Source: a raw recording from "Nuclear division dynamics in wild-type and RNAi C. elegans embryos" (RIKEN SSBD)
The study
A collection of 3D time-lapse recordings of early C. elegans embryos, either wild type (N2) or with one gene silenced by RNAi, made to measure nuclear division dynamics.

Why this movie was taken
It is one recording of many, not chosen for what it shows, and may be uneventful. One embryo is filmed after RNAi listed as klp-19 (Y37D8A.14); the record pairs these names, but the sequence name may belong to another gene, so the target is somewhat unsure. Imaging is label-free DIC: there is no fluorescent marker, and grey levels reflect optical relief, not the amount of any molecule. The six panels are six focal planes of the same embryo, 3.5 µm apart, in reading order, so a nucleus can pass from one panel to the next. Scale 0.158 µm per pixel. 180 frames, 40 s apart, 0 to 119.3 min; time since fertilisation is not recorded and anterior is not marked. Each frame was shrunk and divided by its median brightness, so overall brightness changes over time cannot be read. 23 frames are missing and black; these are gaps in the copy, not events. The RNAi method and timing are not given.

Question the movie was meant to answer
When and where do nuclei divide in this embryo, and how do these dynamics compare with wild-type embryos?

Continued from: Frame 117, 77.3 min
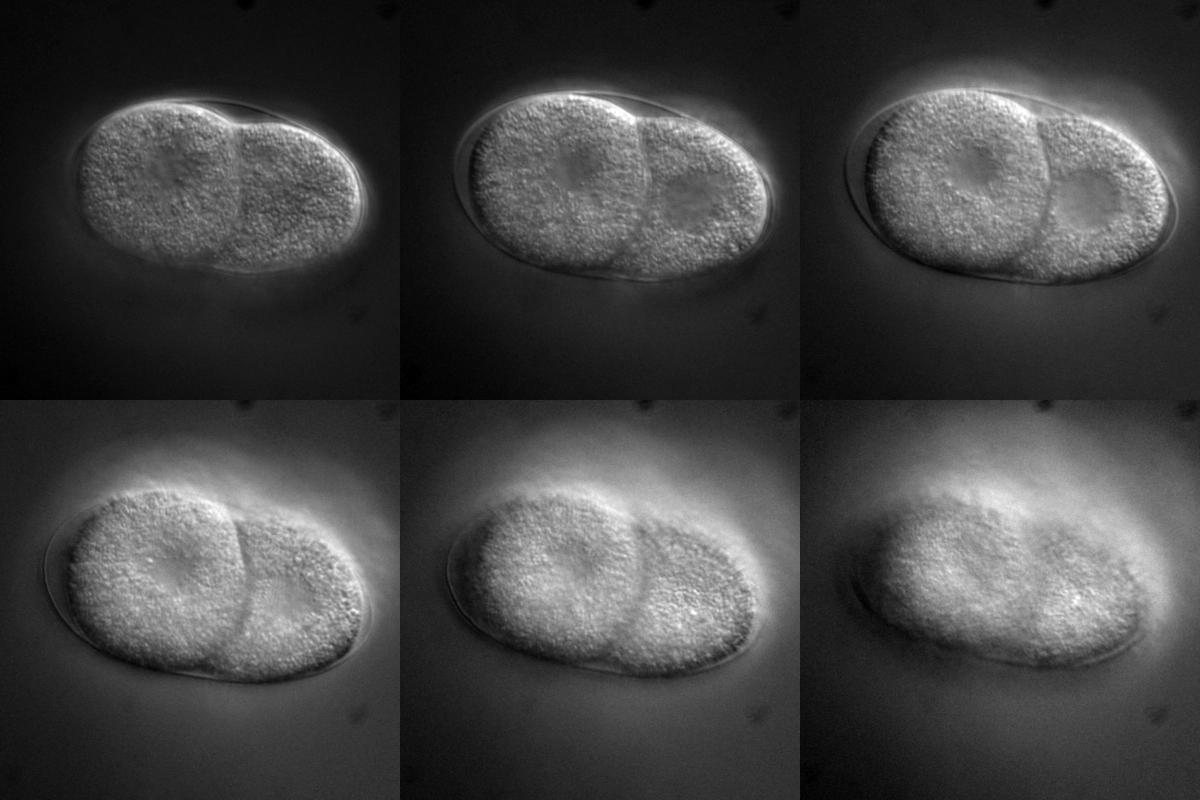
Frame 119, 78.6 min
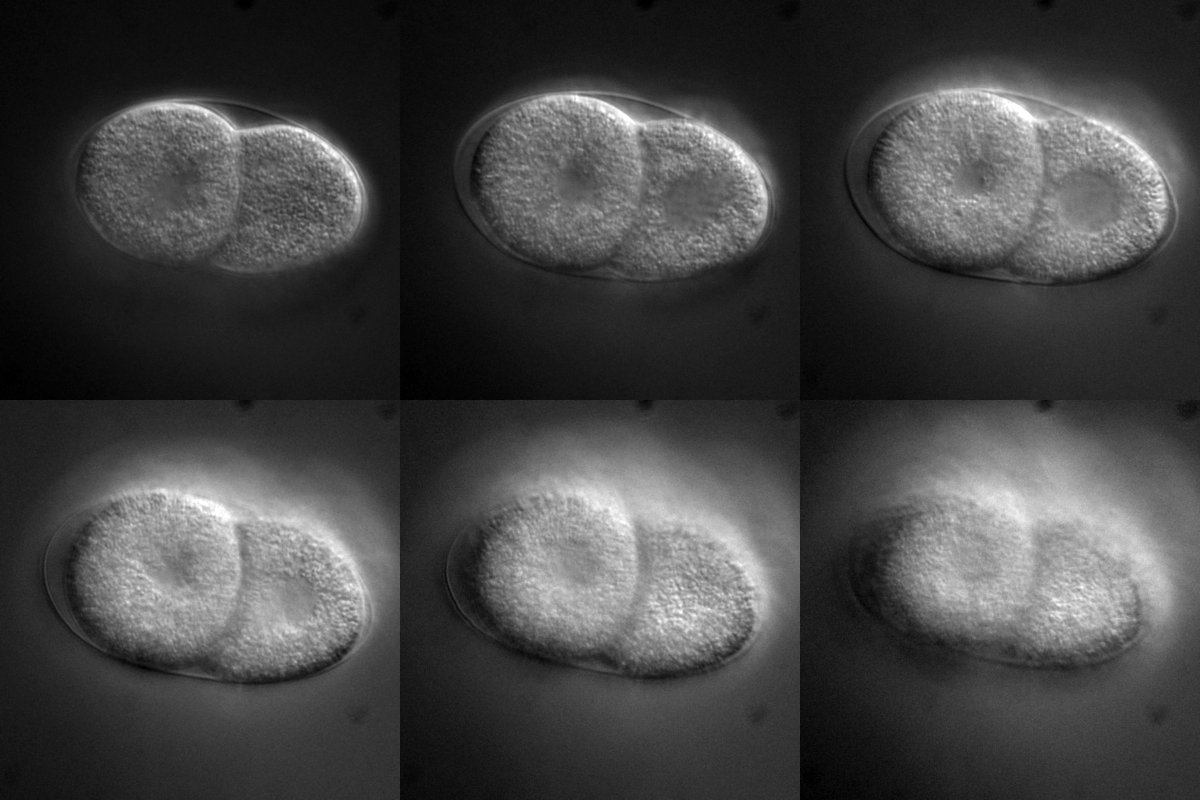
AB has advanced through mitosis, and its spindle probably now stands nearly along the viewing axis, at metaphase or early anaphase. Its clear zone shrinks to a small patch with a dark centre in the third plane, with granule rows radiating from it. Broader clear zones are more distinct in the first plane and in the fifth and sixth, where the deepest was barely visible before. A narrow middle with wider ends fits a spindle capped by centrosome asters that exclude granules and align them along microtubules. This strengthens the transverse-spindle reading; the spread in depth may mean the poles are separating.

AB also rounds further, deepening the clefts beside P1, as mitotic cortical tension would produce; no cleavage furrow is visible. P1 keeps a large, round nucleus and remains in prophase, so the asynchrony persists.

The dark centre could be chromatin or dense spindle material seen end-on, so alignment, the step KLP-19 loss should affect, cannot be judged.

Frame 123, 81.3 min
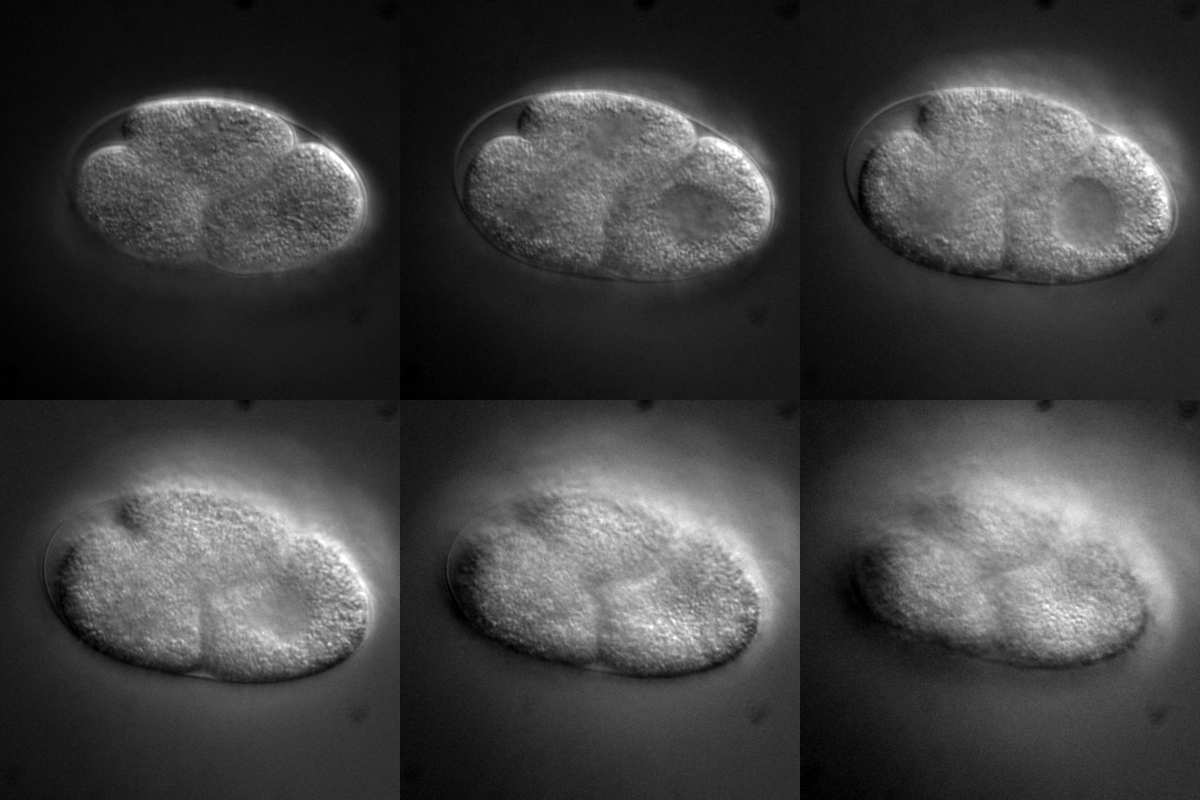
AB has passed through anaphase and is now in cytokinesis, while P1 remains in prophase. By 80.0 min two clear zones lie on opposite sides of AB, within the second and third planes, as expected for separating spindle poles and chromosomes. AB stretches across the embryo, and its free anterior face flattens and begins to dent. By 81.3 min an actomyosin furrow has cut deeply from that face; no continuous membrane yet separates the daughters near the P1 contact.

The spindle no longer points along the viewing axis, so it, AB or the embryo probably rolled within 1.4 min; alternatively, the end-on reading was wrong. The daughters also skew: one slides back over P1, making their contact oblique, while the other stays anterior. In wild type, a spindle elongating inside the confining shell produces this skew and sets ABa, ABp and the dorsal-ventral axis.

Anaphase and furrowing proceed quickly despite the long cycle, but unresolved chromosomes leave lagging chromatin possible.

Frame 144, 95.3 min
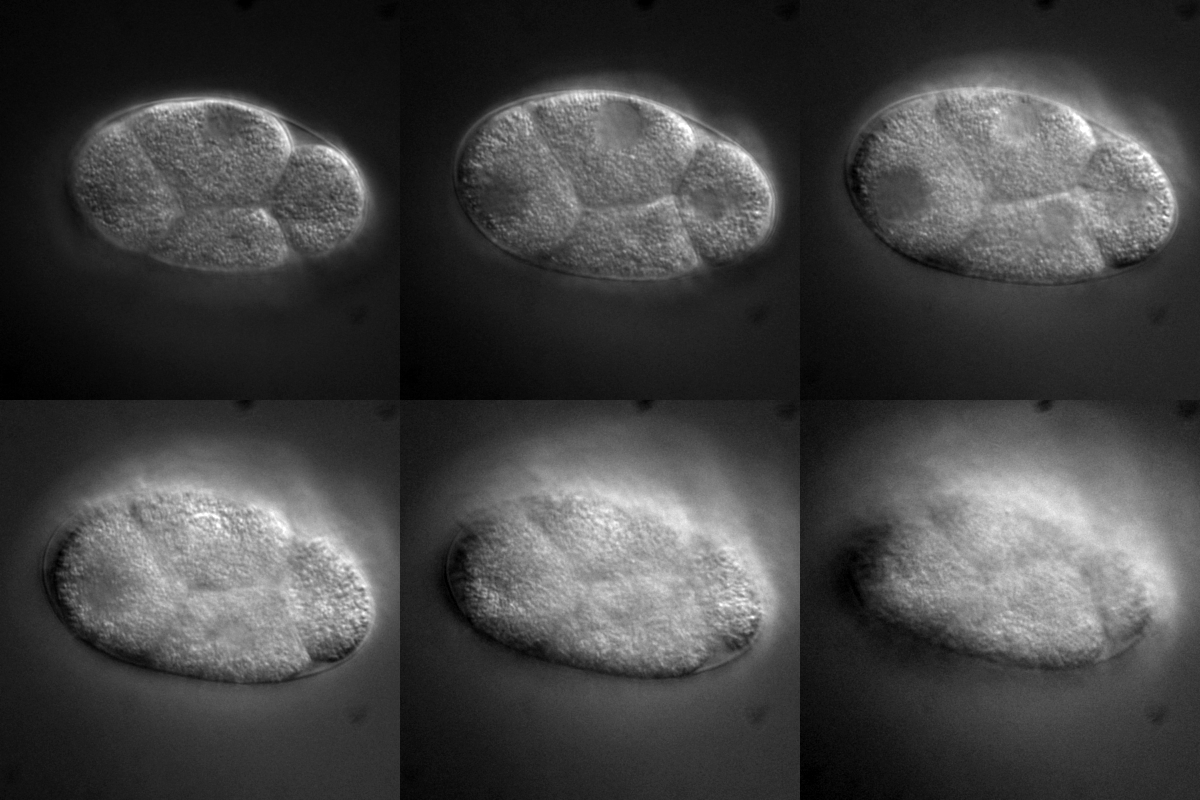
The embryo has reached the four-cell stage: AB's daughters have sealed off and P1 has divided. A membrane separates ABa from ABp in the upper planes by 84 min. P1's round nucleus fades into a clear zone stretched along the long axis by 86 min, consistent with envelope breakdown and an axial spindle. By 90.6 min a furrow cuts off a smaller posterior cell, P2, leaving a larger EMS, the unequal split expected of this lineage.

ABa and ABp each rebuild one main nucleus, and these move toward the anterior and outer cortex, probably pulled through their centrosomes. EMS and P2 also show one clear zone each by 95.3 min, arguing against gross missegregation but not against small chromatin losses.

P1 furrows roughly 8 to 9 min after AB, against about 2 to 3 min in wild type. General slowing explains some of this; a checkpoint that delays P1 more strongly is possible. ABp now touches both P2 and EMS, the arrangement that permits P2 signalling in wild type.

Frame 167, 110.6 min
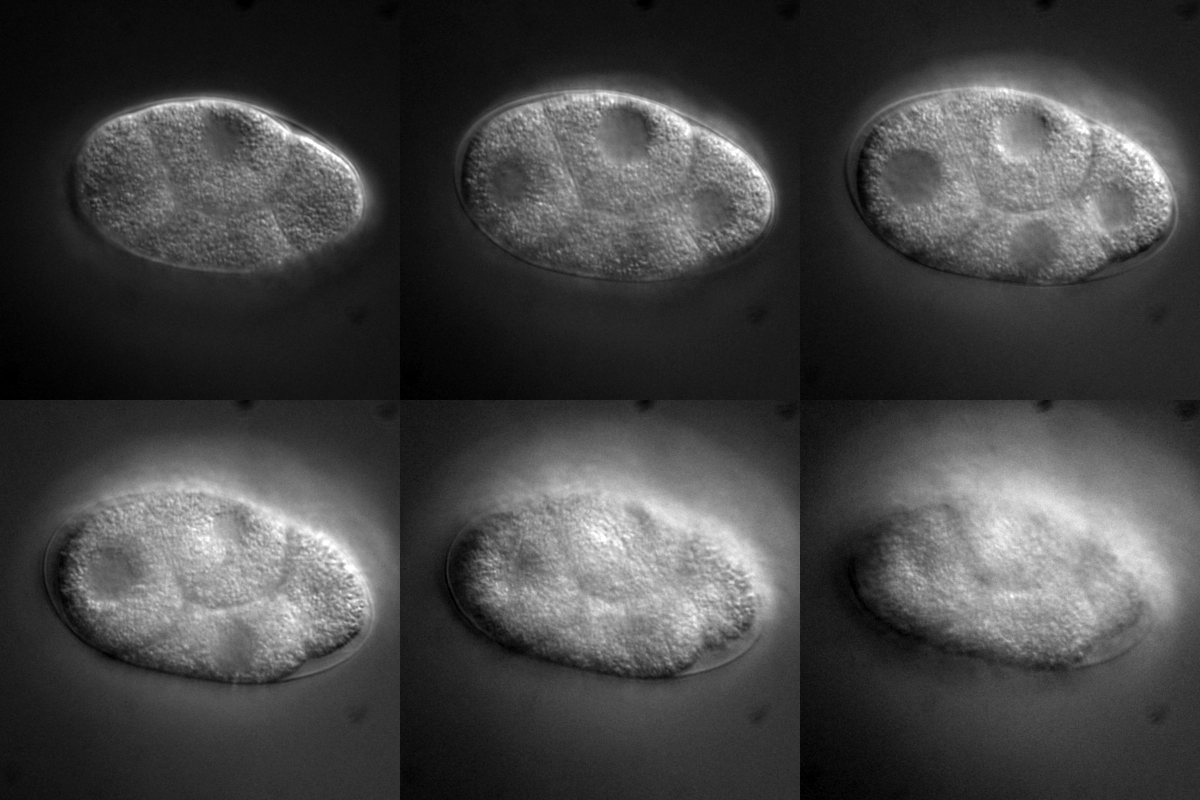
The embryo stays at four cells, with its nuclei growing toward the next mitosis while the cells settle against one another. All four granule-free zones become larger and sharper, as expected when intact nuclei import protein through interphase into prophase. None blurs or gives way to a spindle. Each cell still shows one round main nucleus, which further weakens gross missegregation as a reading but cannot exclude small chromatin losses.

The EMS nucleus moves from near the ABp contact to the opposite, outer cortex, most clearly after 105 min. Pulling on its centrosomes is a likely cause, though the changing shape of EMS may also push it. ABp meanwhile bulges into EMS, reversing their contact curve by 108 min, perhaps because ABp's cortical tension rises before mitosis. P2, nearly spherical until about 100 min, spreads against ABp and closes the cleft between them, as after relaxation from cytokinesis.

ABa and ABp remain undivided 29 min after AB furrowed; wild-type cells usually divide sooner, so the general slowing continues.

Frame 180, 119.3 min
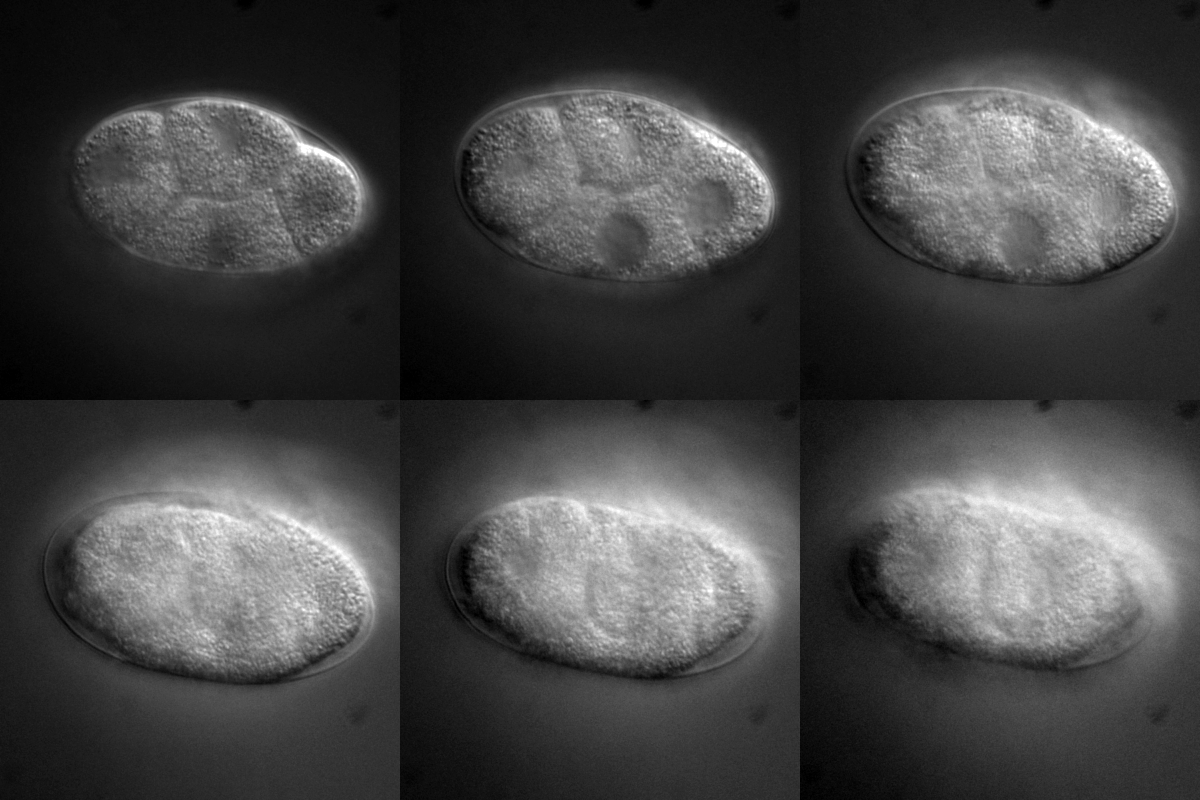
ABa and ABp have entered mitosis almost together, while EMS and P2 still wait. The nuclei of both AB daughters shrink from about 113 min to small clear remnants by 114.6 to 116.6 min, then vanish from the middle planes, consistent with envelope breakdown and spindle assembly.

By 119.3 min faint clear zones lie in both cells near the first planes, and new cell outlines cross the deepest ones. The spindles therefore probably run along the viewing axis, with ABa and ABp elongating in depth, as in the left-right divisions of wild type. A furrow would then lie nearly parallel to the focal planes, so cytokinesis is likely under way but not shown to be complete. EMS and P2, with nuclei still round, shift toward the first planes, perhaps displaced by these elongating cells.

Division order is preserved, but 38 min after AB's furrow the division of ABa and ABp is still not shown to be complete, whereas wild-type embryos of this collection cleave again after about 13 to 16 min. The delay is thus about two and a half times or more, as in the previous cycle. Slowing is clear throughout, its cause is not, and chromosome alignment remains unresolved as the recording ends.

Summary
The zygote divides by coupling chromosome segregation to polarised cortical forces, and granule-free nuclei and spindles reveal the timing. One pronucleus formed at the probable posterior cortex, a second probably arrived from mid-cell at 5 to 7 min, and they met by about 9 min, while a pseudocleavage furrow, probably actomyosin contraction, persisted and relaxed by about 27 min. The pair then moved to mid-cell and turned by 32 min, probably pulled by dynein on astral microtubules. Envelopes broke down at about 38 to 40 min, and a furrow starting at 45.3 min separated larger AB from smaller P1.

Each daughter rebuilt one main nucleus. AB's envelope broke down at about 74 to 76 min and AB furrowed between 80.0 and 81.3 min, skewing over P1 to place ABa and ABp. P1 lost its round nucleus by 86 min and furrowed at 89 to 90.6 min into larger EMS and smaller P2. ABa and ABp entered mitosis nearly together at about 114 to 117 min. At 119.3 min they were probably dividing in depth, while EMS and P2 kept intact nuclei.

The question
The movie largely answers when and where. It shows three divisions: the zygote on its long axis (furrow from 45.3 min), AB across the embryo (80.0 to 81.3 min) and P1 on the long axis (89 to 90.6 min). The ABa and ABp divisions are seen starting but not finishing.

Division order, unequal cleavages, single main nuclei and nuclear movements look like wild type; the timing does not. Zygote and AB furrows are about 35 min apart, against 13 to 15.5 min in four wild-type recordings of the collection. The delay is uneven: pronuclear meeting to envelope breakdown took about 30 min, against about 5 min in the one wild-type recording that shows it, while breakdown to first furrow took about 6 min against 4. The other recording listed for this RNAi target ran close to wild type, about 17 min between furrows, so the strong slowing is not a consistent result of this RNAi. Temperature, differing RNAi strength or poor health of this embryo remain possible. Chromosomes are unresolved. In other work KLP-19 depletion gives severe segregation defects with lagging chromosomes (PMC10634869); no gross sign of that appears here. The sequence name may instead belong to cco-2, a respiratory-chain gene, though this was not confirmed.

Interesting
1. P1 furrowed about 8 to 9 min after AB, against about 2 min in four wild-type recordings and the other RNAi recording, more than general slowing of about two and a half times predicts. A DNA-replication checkpoint, under which P1 is delayed more than AB in other work (PMC5058509), could contribute; so could low energy supply. Confidence is good for the lag and low for the cause. Compare temperature-matched controls, with and without chk-1 depletion, using a histone marker.

2. The pronuclear pair stayed posterior for nearly 20 min, then moved about 7 µm, a seventh of the cell's length, within 4 min. A wild-type embryo of the collection centred within about 2 to 3 min of contact. Dynein pulling or centrosome maturation may have switched on late, or a delayed cell cycle may have held both back; replication stress prolongs this same stage in other work (PMC5058509). Confidence is good for the pause and low for the mechanism. Image tagged tubulin, dynein and a centrosome protein.

3. This embryo and the other one listed for the same RNAi differ about twofold in cycle length although their cleavage patterns match. Confidence is good for the difference and low for its source. Measure target knockdown, and test cooling, hypoxia and cco-2 RNAi against klp-19 RNAi, to see which reproduces a long interphase with little change in cleavage pattern.

